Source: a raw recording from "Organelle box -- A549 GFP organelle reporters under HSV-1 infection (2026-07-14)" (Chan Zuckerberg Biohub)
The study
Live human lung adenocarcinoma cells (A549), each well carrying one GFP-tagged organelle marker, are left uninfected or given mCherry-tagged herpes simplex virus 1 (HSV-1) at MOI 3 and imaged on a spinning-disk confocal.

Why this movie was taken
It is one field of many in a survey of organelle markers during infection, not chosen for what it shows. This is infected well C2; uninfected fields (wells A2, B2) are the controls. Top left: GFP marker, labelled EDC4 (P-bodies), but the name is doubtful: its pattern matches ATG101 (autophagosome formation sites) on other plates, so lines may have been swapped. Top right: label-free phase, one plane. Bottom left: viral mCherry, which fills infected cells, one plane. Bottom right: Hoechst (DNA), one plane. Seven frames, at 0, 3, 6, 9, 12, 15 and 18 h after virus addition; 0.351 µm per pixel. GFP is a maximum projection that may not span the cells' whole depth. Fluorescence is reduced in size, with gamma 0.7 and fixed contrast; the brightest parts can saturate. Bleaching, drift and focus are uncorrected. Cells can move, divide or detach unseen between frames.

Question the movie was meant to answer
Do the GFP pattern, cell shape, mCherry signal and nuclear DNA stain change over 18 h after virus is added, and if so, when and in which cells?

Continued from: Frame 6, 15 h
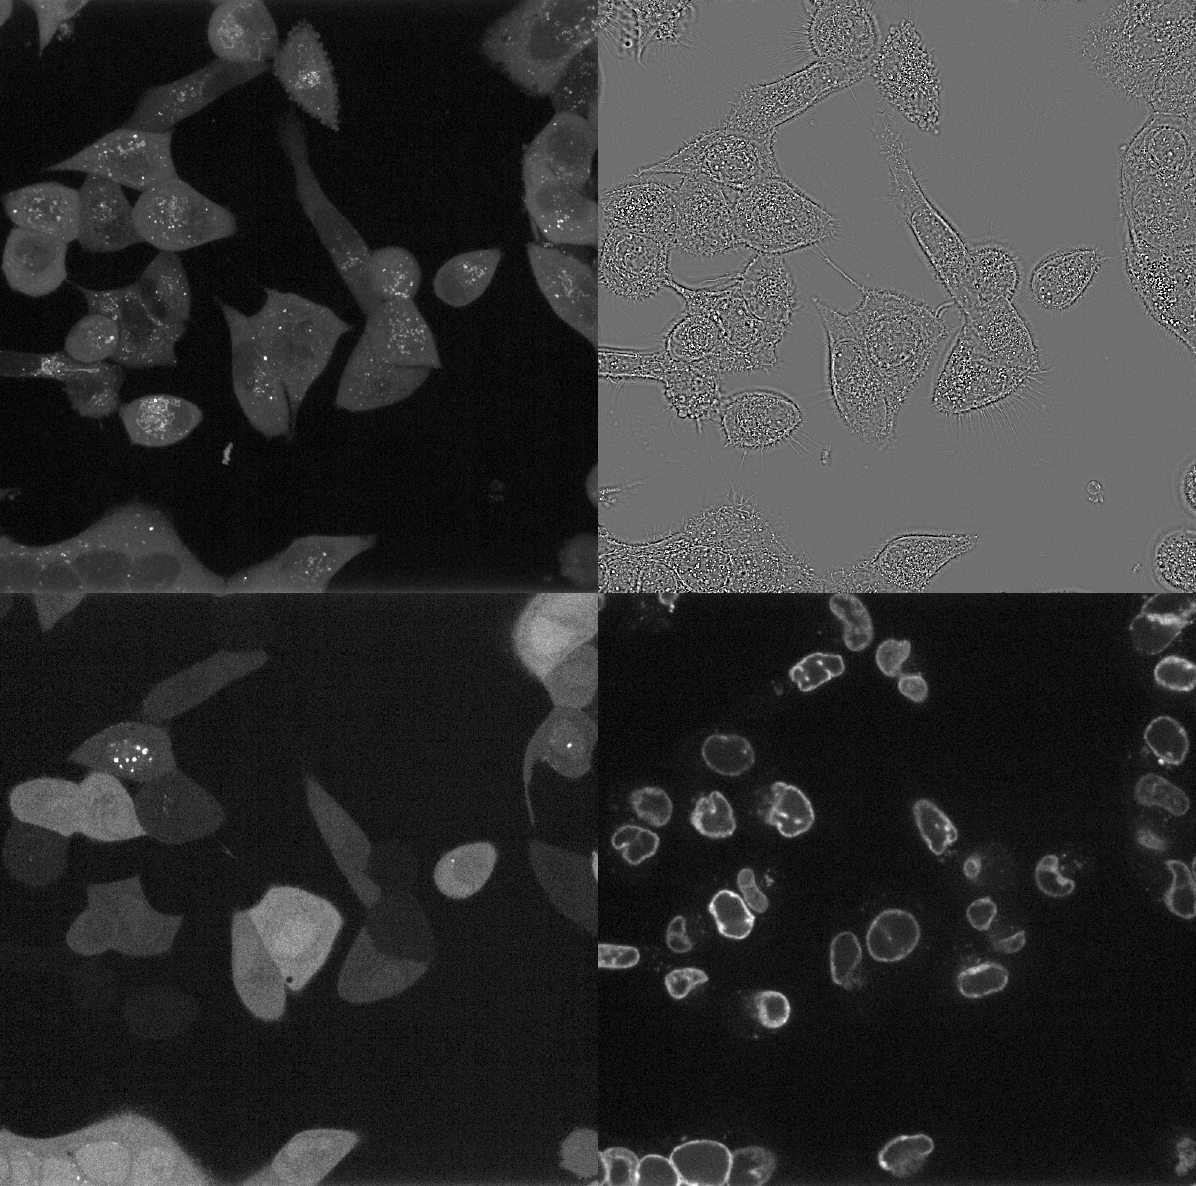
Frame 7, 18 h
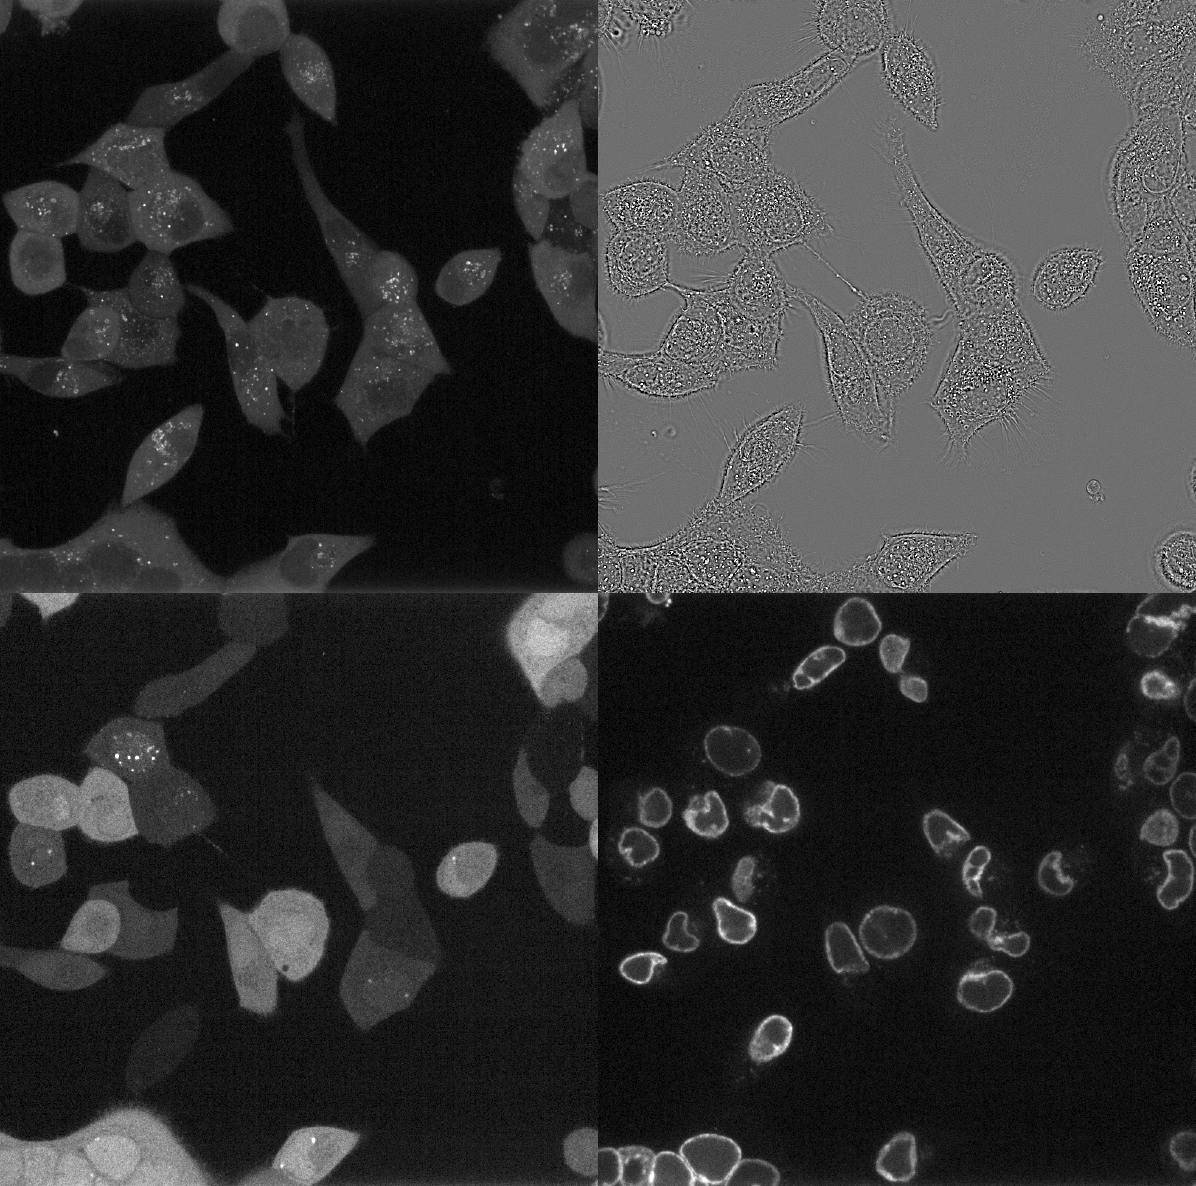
HSV-1 gene expression has now reached nearly every cell in view, at very unequal levels and without widespread detachment or death by 18 h. Only the binucleate blebby cell and one cell of the left cluster lack detectable mCherry. The cell at the top has brightened about sixfold as its lobed, textured nucleus became round and rimmed. The spotted cell's nucleus has swollen by about a quarter, consistent with expanding replication compartments, while its spots persist. Smaller mCherry spots now dot a few other positive cells, mostly over nuclei; these may be late accumulations of the viral reporter.

The infected sheet stays retracted: cells cover about a third of the field, against about three quarters in uninfected wells, where cells kept spreading. Individual shape remains reversible: the blebby negative cell has smoothed into a spindle, still with textured chromatin, and the cell with crowded puncta has elongated. The central cell has drawn in and rounded.

GFP strands are now rare. The top cell has lost its strands and nearly all puncta, as the central cell did, while the elongated cell keeps coarse, bent strands and many positive cells keep puncta. Strands therefore give way to either puncta or diffuse signal, and the marker's identity is not settled. The nuclei at the lower edge are now mostly rimmed within continuous mCherry, which fits a fused, multinucleate cell.

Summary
HSV-1 delivers its DNA to the nucleus and, from other work, switches on genes in waves while replication compartments push host chromatin to the rim (PMC6832731). At 0–3 h these A549 cells moved and reshaped without detectable mCherry. At 6 h one central cell was clearly positive, its nucleus hollow and rimmed, and about six others were barely detectable. About fourteen others were positive by 9 h and nearly all by 18 h, at very unequal levels. That staggering probably reflects unequal genome doses or start times, although secondary spread could contribute late. Nuclei changed from textured or lobed to rimmed and void-filled at about the time mCherry appeared in each cell. Cells retracted from 6 h, halving the area they covered, while uninfected cells spread; yet several rounded or blebby cells later respread or elongated. From 9 h, at least eight positive cells in turn gathered GFP into winding strands, which mostly resolved by 18 h into puncta or diffuse signal. Two lower-edge cells probably fused between 6 and 9 h. Widespread detachment was not seen.

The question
Largely answered. mCherry: none at 0–3 h, one clear and about six faint cells at 6 h, then most cells by 12 h and nearly all by 18 h. Hoechst: hollowing in a few nuclei at 6 h and most by 15–18 h, always in cells with some mCherry; two measured uninfected fields had no hollowed nuclei by the same criterion. Shape: cells covered 59% of the field at 3 h and 32% at 18 h, while three uninfected fields rose to 72–75%, so imaging stress alone does not explain retraction. Single contracted or blebby cells do not mark infection: negative and uninfected cells also show this. GFP: most cells keep puncta, but transient strands appear in positive cells from 9 h and were not seen in the uninfected fields inspected; the central and top cells lose most puncta. The marker's identity remains unresolved.

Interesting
1. GFP strands appear in individual infected cells, at different hours, then resolve (9–18 h). If the marker is ATG101, initiation machinery may be spreading along remodelled membranes; aligned puncta or an effect of GFP tagging are alternatives. Confidence is good that strands occur and are absent from the controls inspected, low on cause. Test: image every 10 minutes with ER, Golgi and LC3 markers, verify the line, and compare ICP34.5-deficient virus.

2. One cell gathered bright mCherry spots inside its nucleus, clear from 9 h, despite modest diffuse signal; smaller spots appeared elsewhere later. Replication-compartment or capsid-assembly sites are possible if the reporter is fused to a viral protein; aggregates are an alternative. Confidence is good that they are nuclear, low on identity. Test: check the virus construct, take z-stacks and stain for VP5 and ICP8.

3. Two lower-edge cells separated by a gap at 6 h shared continuous cytoplasm by 9 h, and at 12 h a textured nucleus lay in bright mCherry beside hollow ones. Fusion is likely; overlap is the alternative, and earlier paired nuclei explain part of the multinucleation. Confidence is moderate, because the field edge cuts the cell. Test: mix differently labelled cells, add a membrane dye, and use gB-deficient virus.

